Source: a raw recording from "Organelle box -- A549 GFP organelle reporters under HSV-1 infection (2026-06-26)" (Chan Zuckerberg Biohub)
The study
Live A549 human lung adenocarcinoma cells, each well carrying one of six GFP-tagged markers, are left uninfected or given mCherry-tagged herpes simplex virus 1 (HSV-1) at MOI 3 and imaged on a spinning-disk confocal.

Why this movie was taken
It is one of 32 infected fields (wells B4, C4) with the ACTB marker; 9 uninfected fields (well A4) are controls. The collection pairs organelle reporters with label-free, virus and DNA images; this field was not chosen for what it shows. One field of well C4 is shown in four panels. Top left: GFP-tagged ACTB (actin cytoskeleton), a maximum projection that may not span the cells' whole depth. Top right: label-free phase reconstructed from brightfield, one plane. Bottom left: virus mCherry, which fills infected cells, one plane. Bottom right: Hoechst (DNA), one plane. Seven frames, at 0, 3, 6, 9, 12, 15 and 18 h after virus was added; 0.352 µm per pixel. Cells can move, divide or detach unseen between frames. Contrast is fixed, with gamma 0.7; the brightest parts can saturate. Bleaching, drift and focus are uncorrected. Fields of one well may overlap and are not independent replicates.

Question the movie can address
Do the actin reporter, cell shape, viral mCherry and DNA stain change over 18 h after virus addition, and if so when and in which cells?

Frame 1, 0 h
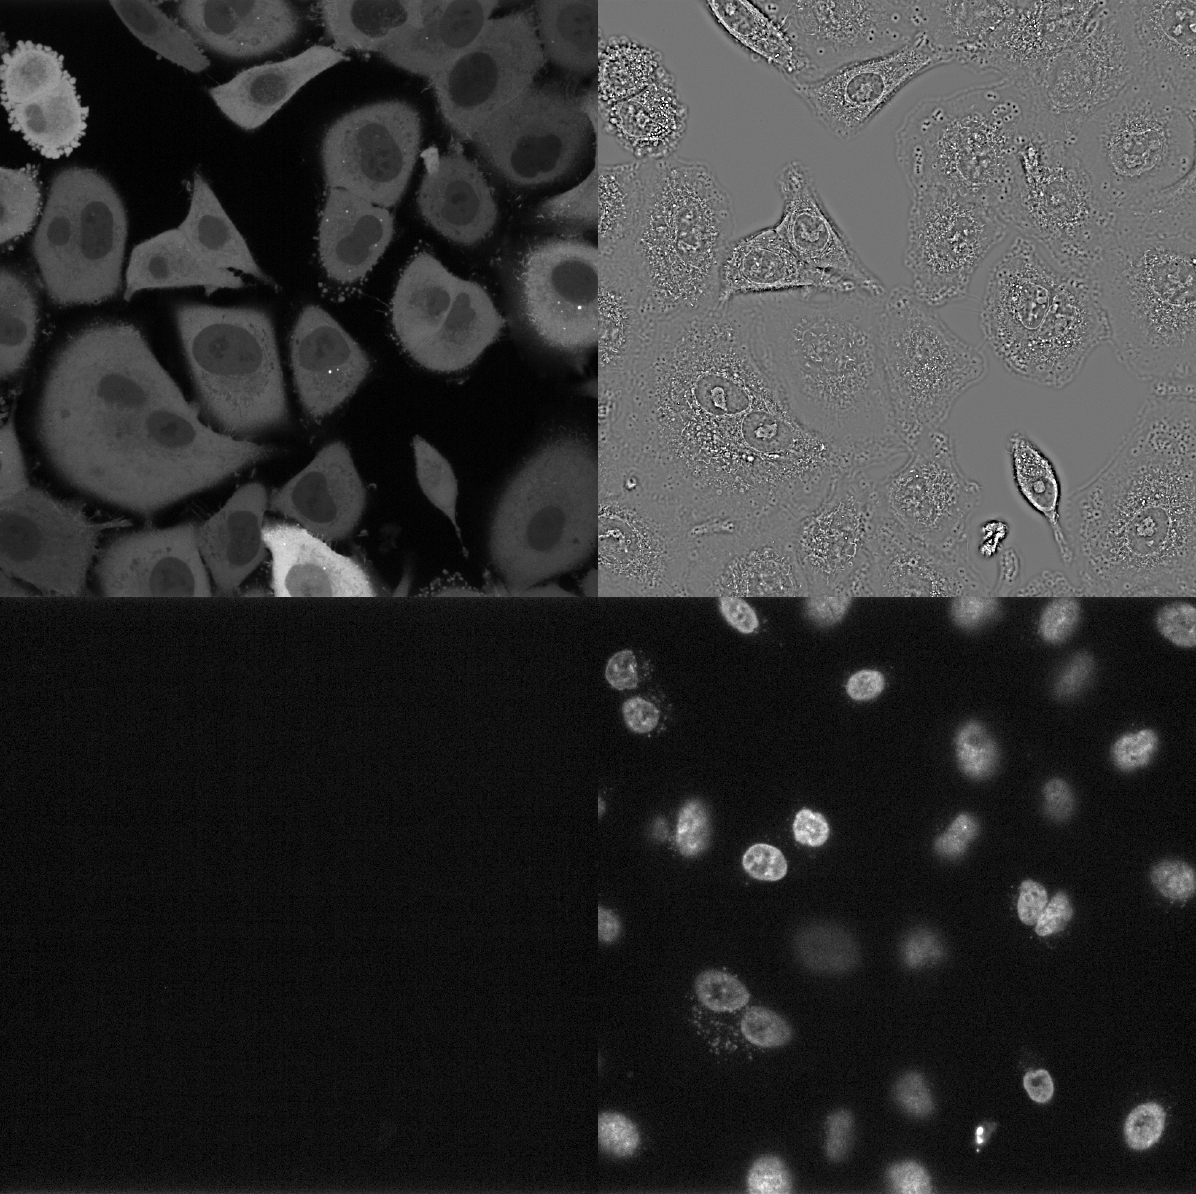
These A549 lung epithelial cells hold their shape with actin, which cycles between soluble monomers and filaments that build the cortex, protrusions and adhesion-linked bundles. The ACTB reporter shows both pools together, so its mostly smooth cytoplasmic signal, dimmer in the nuclei, probably includes much unpolymerised actin; fine edge projections mark some of the filamentous pool. Brightness differs widely between cells, probably from unequal reporter expression or cell thickness, so each cell is best compared with itself.

At 0 h the culture is subconfluent and heterogeneous. Most cells are flat and well spread, a few are spindle-shaped or angular, and a compact pair covered in small protrusions may be recently divided daughters still respreading. One large cell appears binucleate. Hoechst shows oval interphase nuclei with textured chromatin, while a small, condensed, DNA-bright clump is probably a dead-cell remnant that predates any viral effect.

No cell shows mCherry above background, as expected before viral gene expression. In other work, HSV-1 capsids travel along microtubules to nuclear pores, and viral DNA replication compartments then displace host chromatin as cells often round up. At MOI 3, random delivery predicts about 95% of cells receive virus, though not in synchrony. The experiment asks whether mCherry onset precedes changes in actin, shape and DNA cell by cell.

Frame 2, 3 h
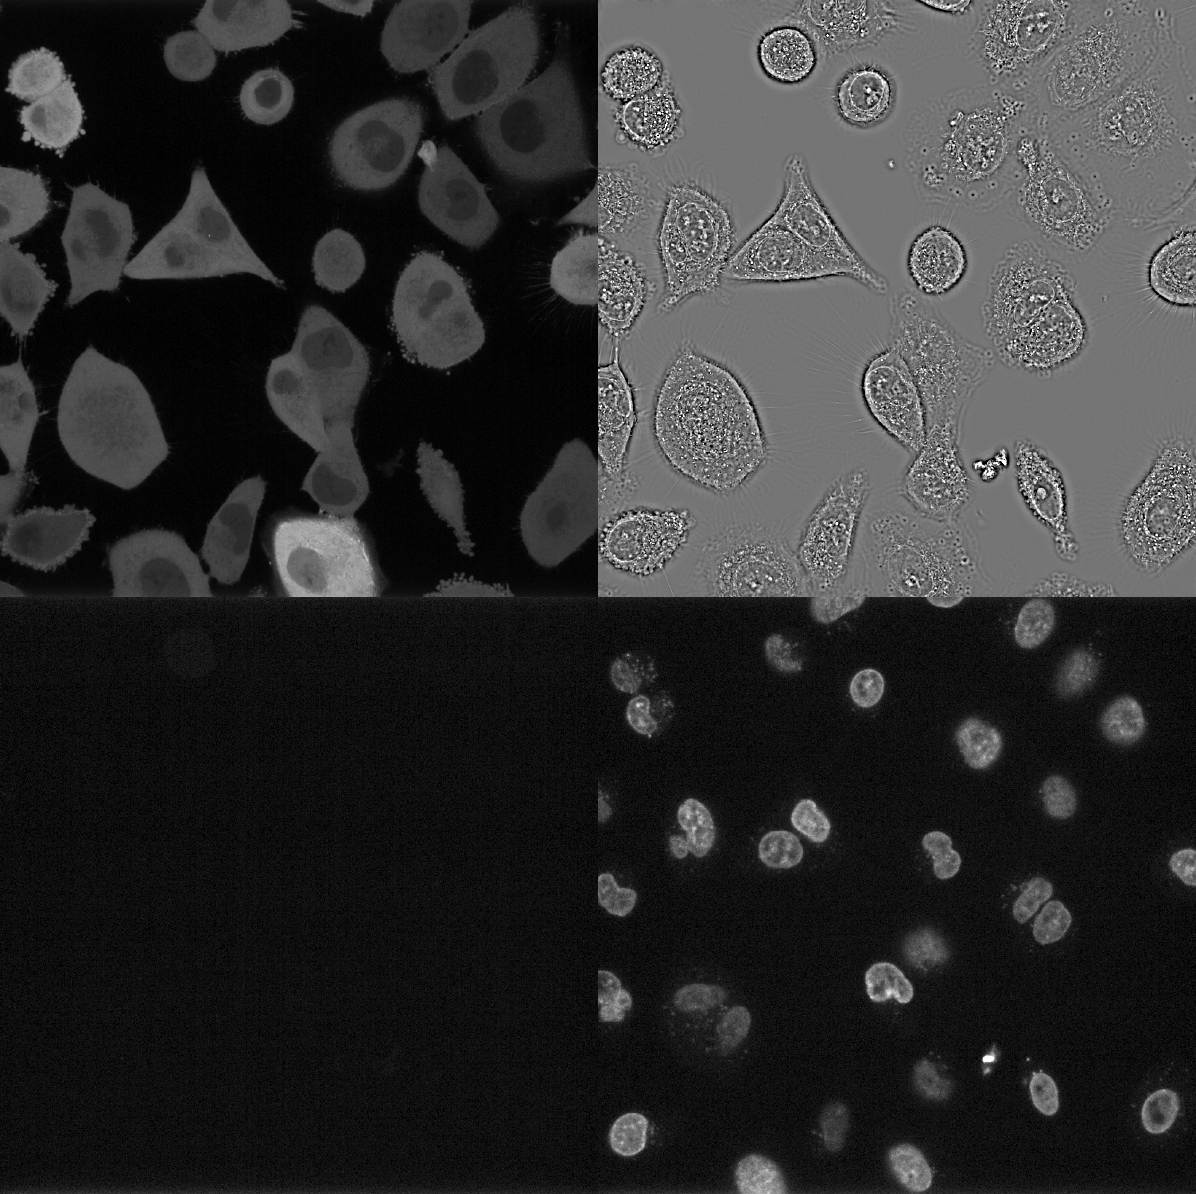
Many A549 cells are pulling in their edges, so the loose sheet has opened into separated cells and cell cover has fallen from about 60% to 40% of the field. The large binucleate cell keeps both nuclei but has lost much of its spread area, and thin fibres, probably retraction fibres still stuck to the substrate, radiate from several shrunken cells. Three cells are now nearly round. Their nuclei lack the compact chromosomes of mitosis, and one is still bilobed, so this is probably loss of adhesion with cortical contraction rather than division. Small knobs fringe other cells, perhaps blebs or retraction remnants. ACTB stays mostly diffuse, and nuclei look less distinct in some contracted cells, probably because thicker cytoplasm overlies them.

Only one rounded cell shows very faint mCherry. Shape change therefore precedes detectable reporter in most cells, though early viral expression could still lie below detection. Cells in two uninfected fields of the same experiment stay flat and gain cover over these 3 h, so repeated imaging and dye alone are unlikely causes; entering virus, its first gene products or something else in the inoculum remain possible.

The knobbly pair has not respread, weakening my earlier recent-division reading.

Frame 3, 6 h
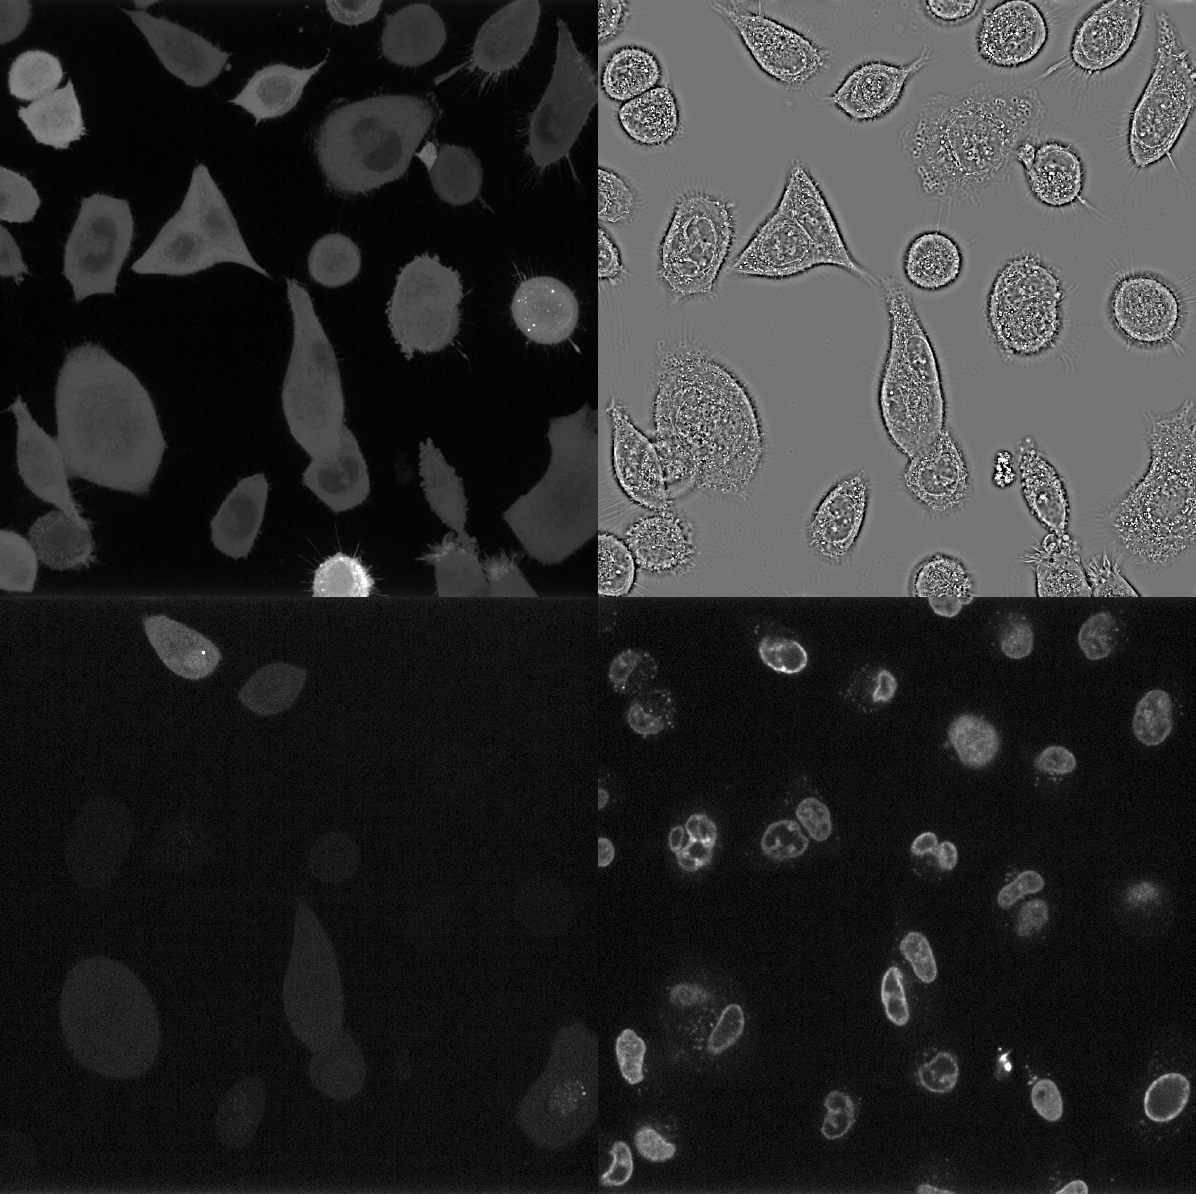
HSV-1 gene expression has become detectable by 6 h, but not in step. mCherry is strongest in a spindle-shaped cell, weaker in its neighbour and in a broad spread cell, and faint in several others. Small mCherry spots overlie the spread cell's nucleus, possibly viral protein gathering at replication or assembly sites.

Host chromatin is also reorganising. Several nuclei have lost their even texture and now show a bright Hoechst rim or dark interior pockets, as expected if growing viral replication compartments push chromatin outward, as in other HSV-1-infected cells [PMC6832731]. One member of the triangular pair shows such pockets while its mCherry is only a trace with faint puncta; its partner lacks mCherry and keeps more even chromatin. The nuclear change and reporter onset therefore tend to coincide cell by cell, and chromatin can open while the reporter is barely detectable.

Contraction deepens to about a third of the field covered, but does not track mCherry: the brightest ACTB cell has shrunk to a ball on retraction fibres without obvious mCherry, while a large positive cell stays comparatively spread. Another rounded cell carries about ten ACTB puncta, perhaps actin aggregates or vesicle-associated actin. The two brightest mCherry cells lie where two rounded cells were at 3 h, so that rounding was probably reversible, not steady loss of adhesion.

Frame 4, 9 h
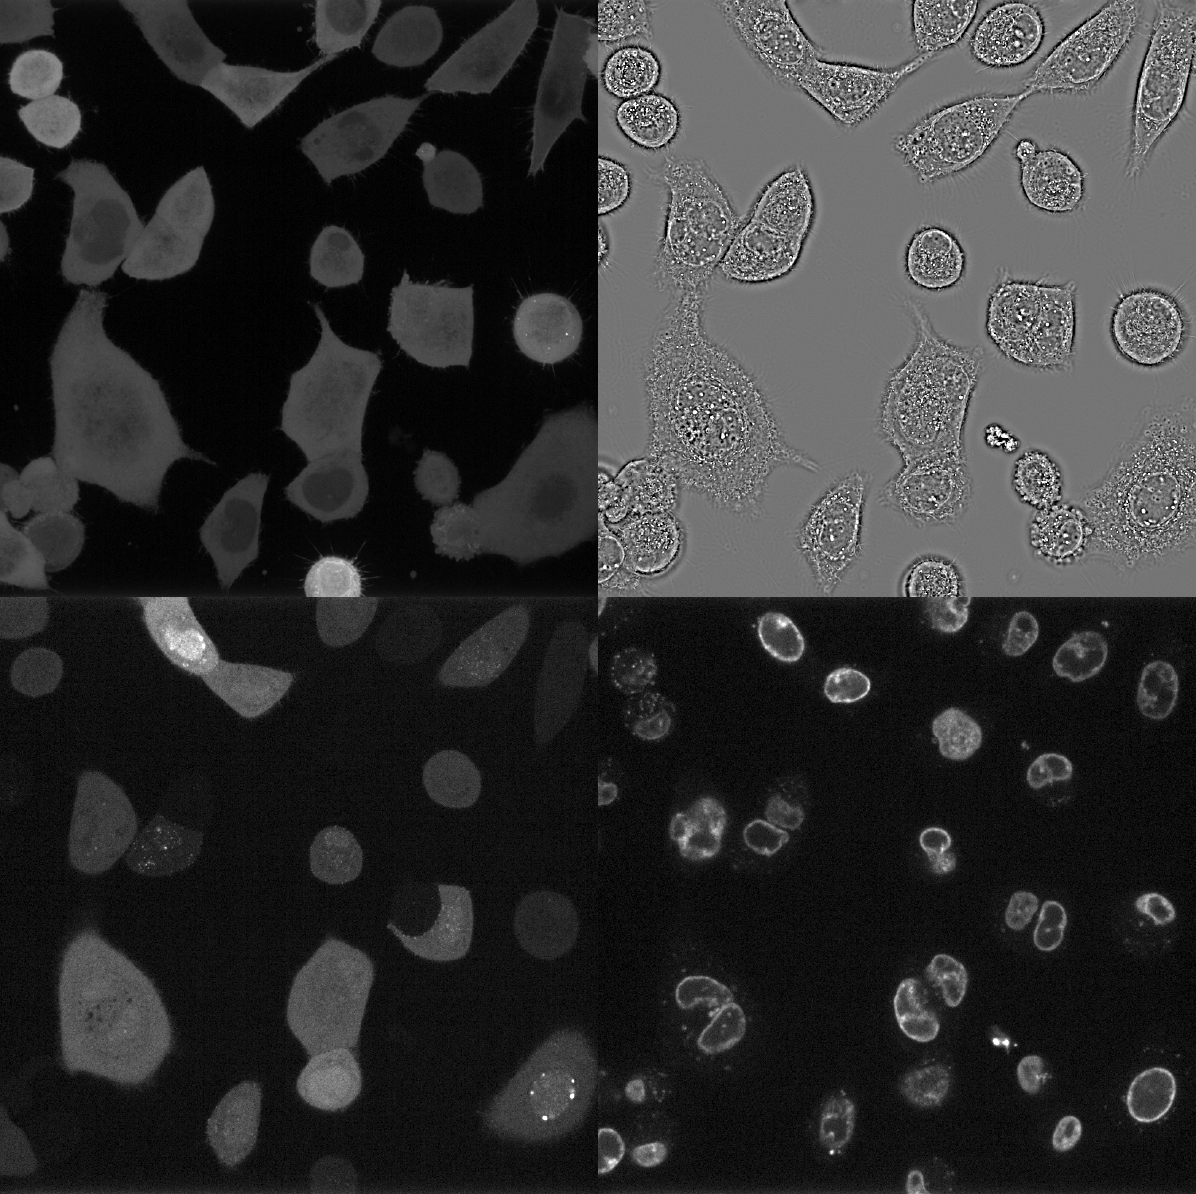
HSV-1 expression is rising across most of the population. The earliest positive cell now concentrates mCherry over its nucleus, with bright spots around it, while the broad spread cell gathers spots within or along its nuclear rim. These probably mark viral protein at replication or assembly sites. Other cells brighten diffusely, and a member of the former triangular pair gains scattered puncta, perhaps virions or vesicles.

Hollow, Hoechst-rimmed nuclei are now common, consistent with viral compartments displacing host chromatin. One elongated cell without detectable mCherry keeps evenly textured chromatin, supporting that link, yet it has narrowed from a flat disc, so shape change does not require detectable reporter.

Several mCherry-positive cells have spread or extended processes, while a pair near the debris has rounded up with no mCherry above background. Expression therefore still does not predict contraction. The rounded cell's ACTB puncta have mostly faded, arguing against stable aggregates.

mCherry stops sharply across the square body with two nuclei, filling a crescent around a barely labelled partner. These are two closely apposed cells, already divided by a seam in ACTB at 0 h and distinct from the large binucleate cell. Only the crescent cell's nucleus is hollow, so two touching neighbours are at different stages of infection.

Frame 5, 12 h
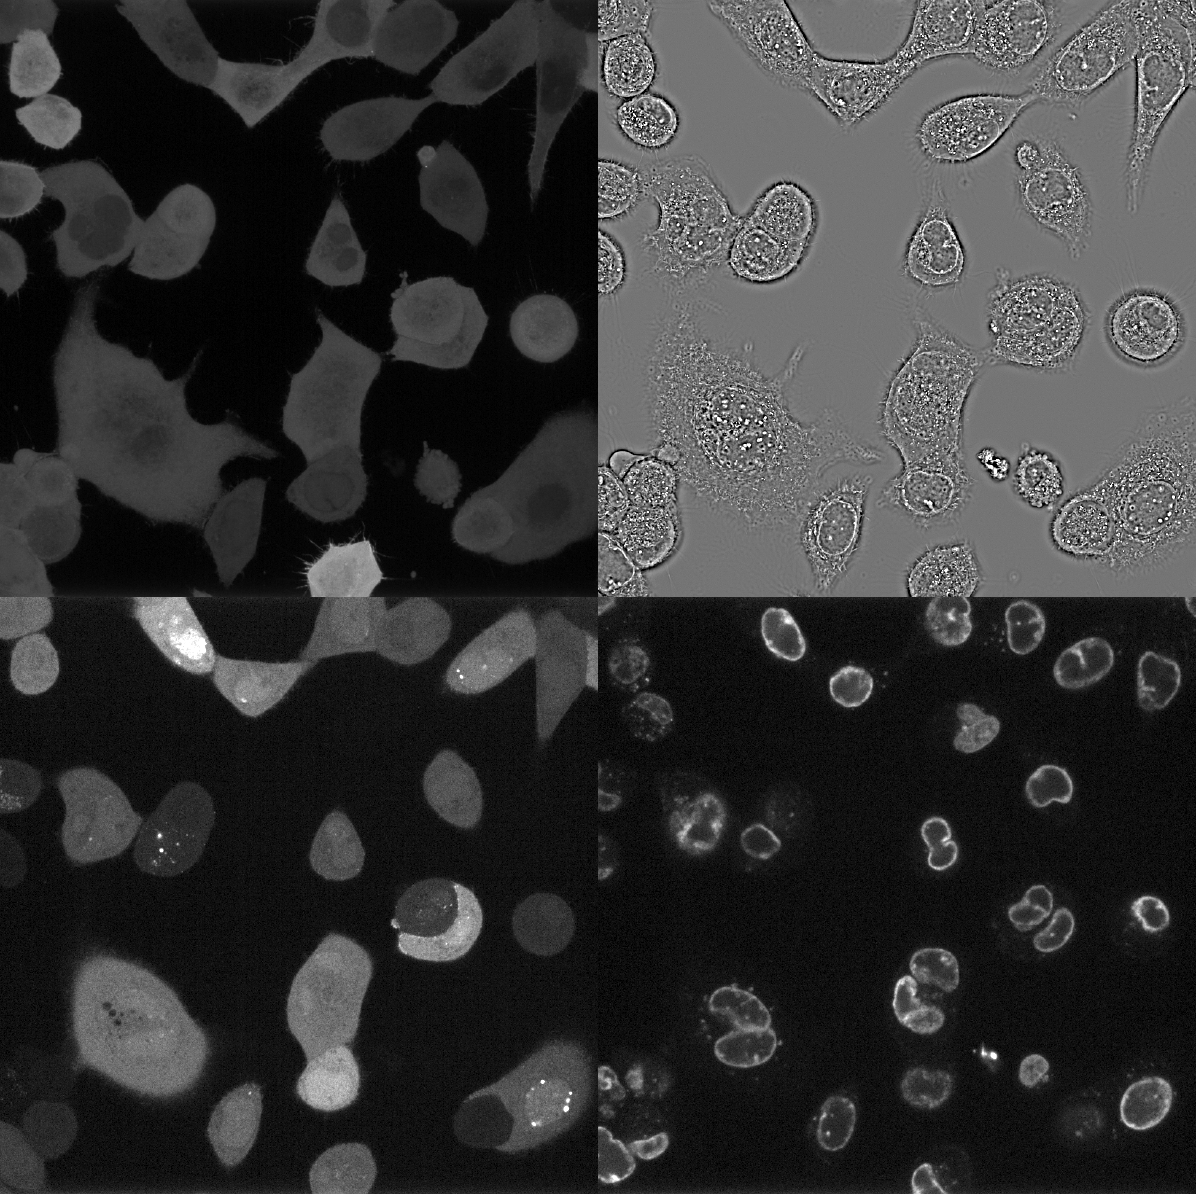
HSV-1 expression keeps rising without forcing infected cells to stay contracted. mCherry brightens in most cells, including one beside the top chain that was near background at 9 h. Meanwhile several rounded cells respread into angular or teardrop shapes, and the large positive cell extends a broad, forked protrusion, so these cells can still remodel actin and re-adhere.

Viral protein also becomes more concentrated: the earliest cell is near saturation over its nucleus, and others gain fewer, brighter spots, perhaps assembly sites or aggregates. Hollow, Hoechst-rimmed nuclei now predominate, even in weakly labelled cells, while the mCherry-negative teardrop cell, the elongated cell of 9 h, keeps chromatin throughout its nucleus.

The square pair has become a rounded, weakly labelled cell cupped by its bright neighbour, and the inner cell's nucleus is now hollow too, so it is following its neighbour into infection. The broad spread cell now cups another rounded cell. The sharp mCherry boundaries argue against fusion; this is probably overlap or partial engulfment.

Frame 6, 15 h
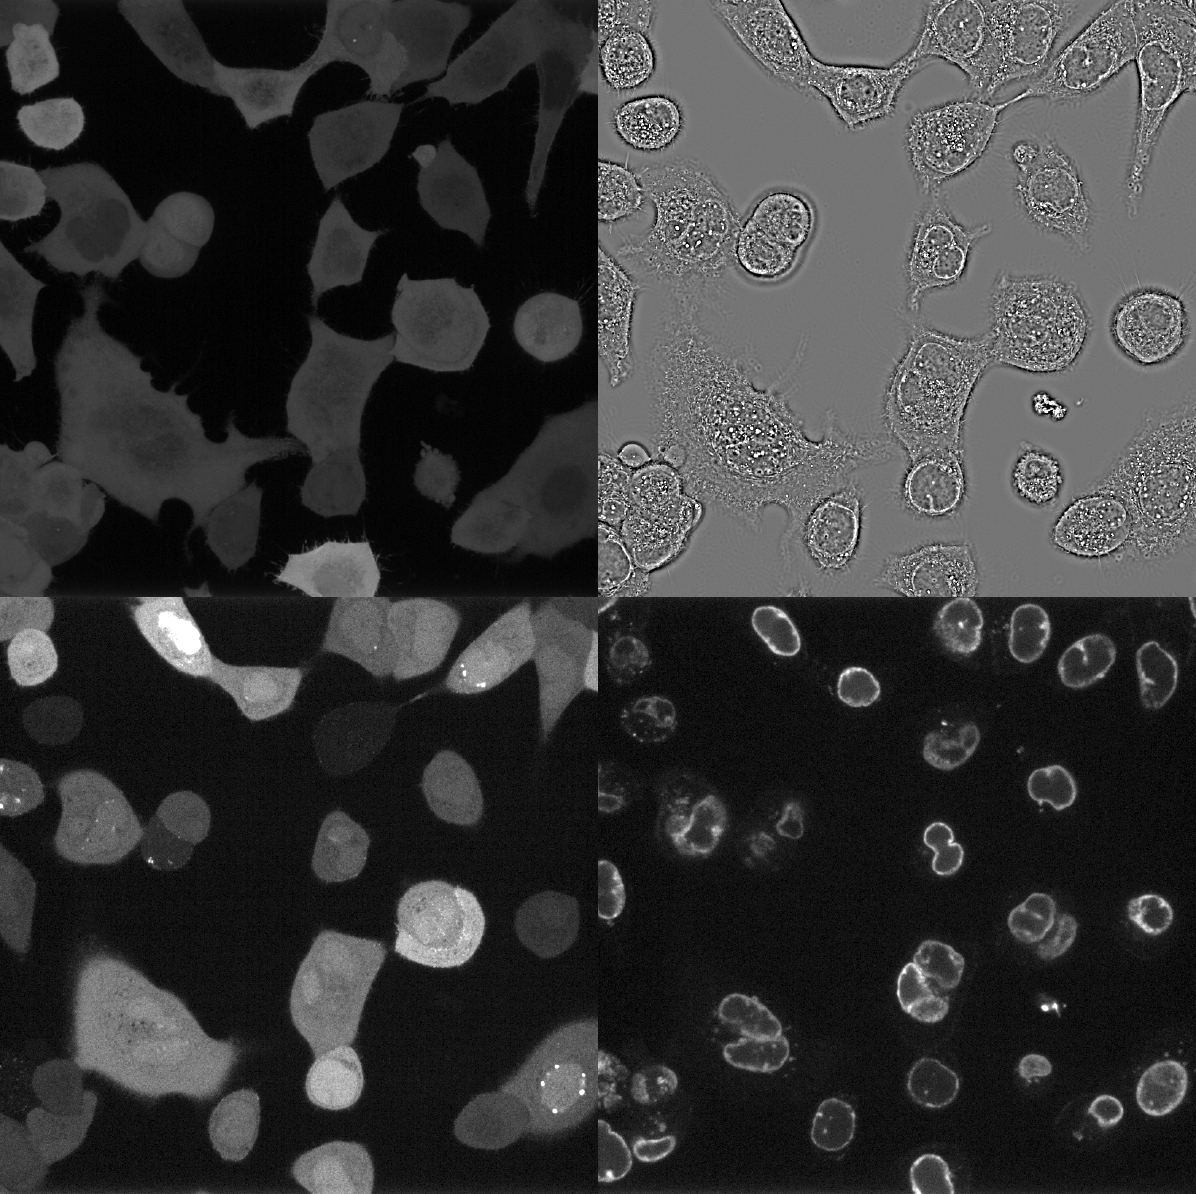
The last holdouts are entering the viral programme. The teardrop cell, mCherry-negative at 12 h, now has faint mCherry, and its nucleus has opened dark pockets without outgrowing its 9 h size; it also broadened, so early expression did not stop it reshaping. A thin, mCherry-filled process links it to an infected neighbour. The delay could reflect a slow first infection or virus passed on by that neighbour; the movie cannot tell which. Several rounded cells, one of them cupped by the broad spread cell, also become weakly or more clearly positive. The small knobbly cell near the debris stays negative, with a compact nucleus, so it may be dying or unable to support expression.

Elsewhere mCherry rises in nucleus and cytoplasm together, staying somewhat higher over many hollow nuclei, as host chromatin stays at the rim. Adhesion persists: the brightest ACTB cell spreads further.

The former triangular pair, now a rounded doublet, has swapped order. The spotted cell that expressed first has dimmed and its rimmed nucleus has become a small, faint, granular remnant, probably early degeneration, while its partner brightens past it.

The cupped cell has jumped to nearly its bright neighbour's mCherry level. A boundary and two separate nuclei remain, so rapid expression of its own explains this better than fusion.

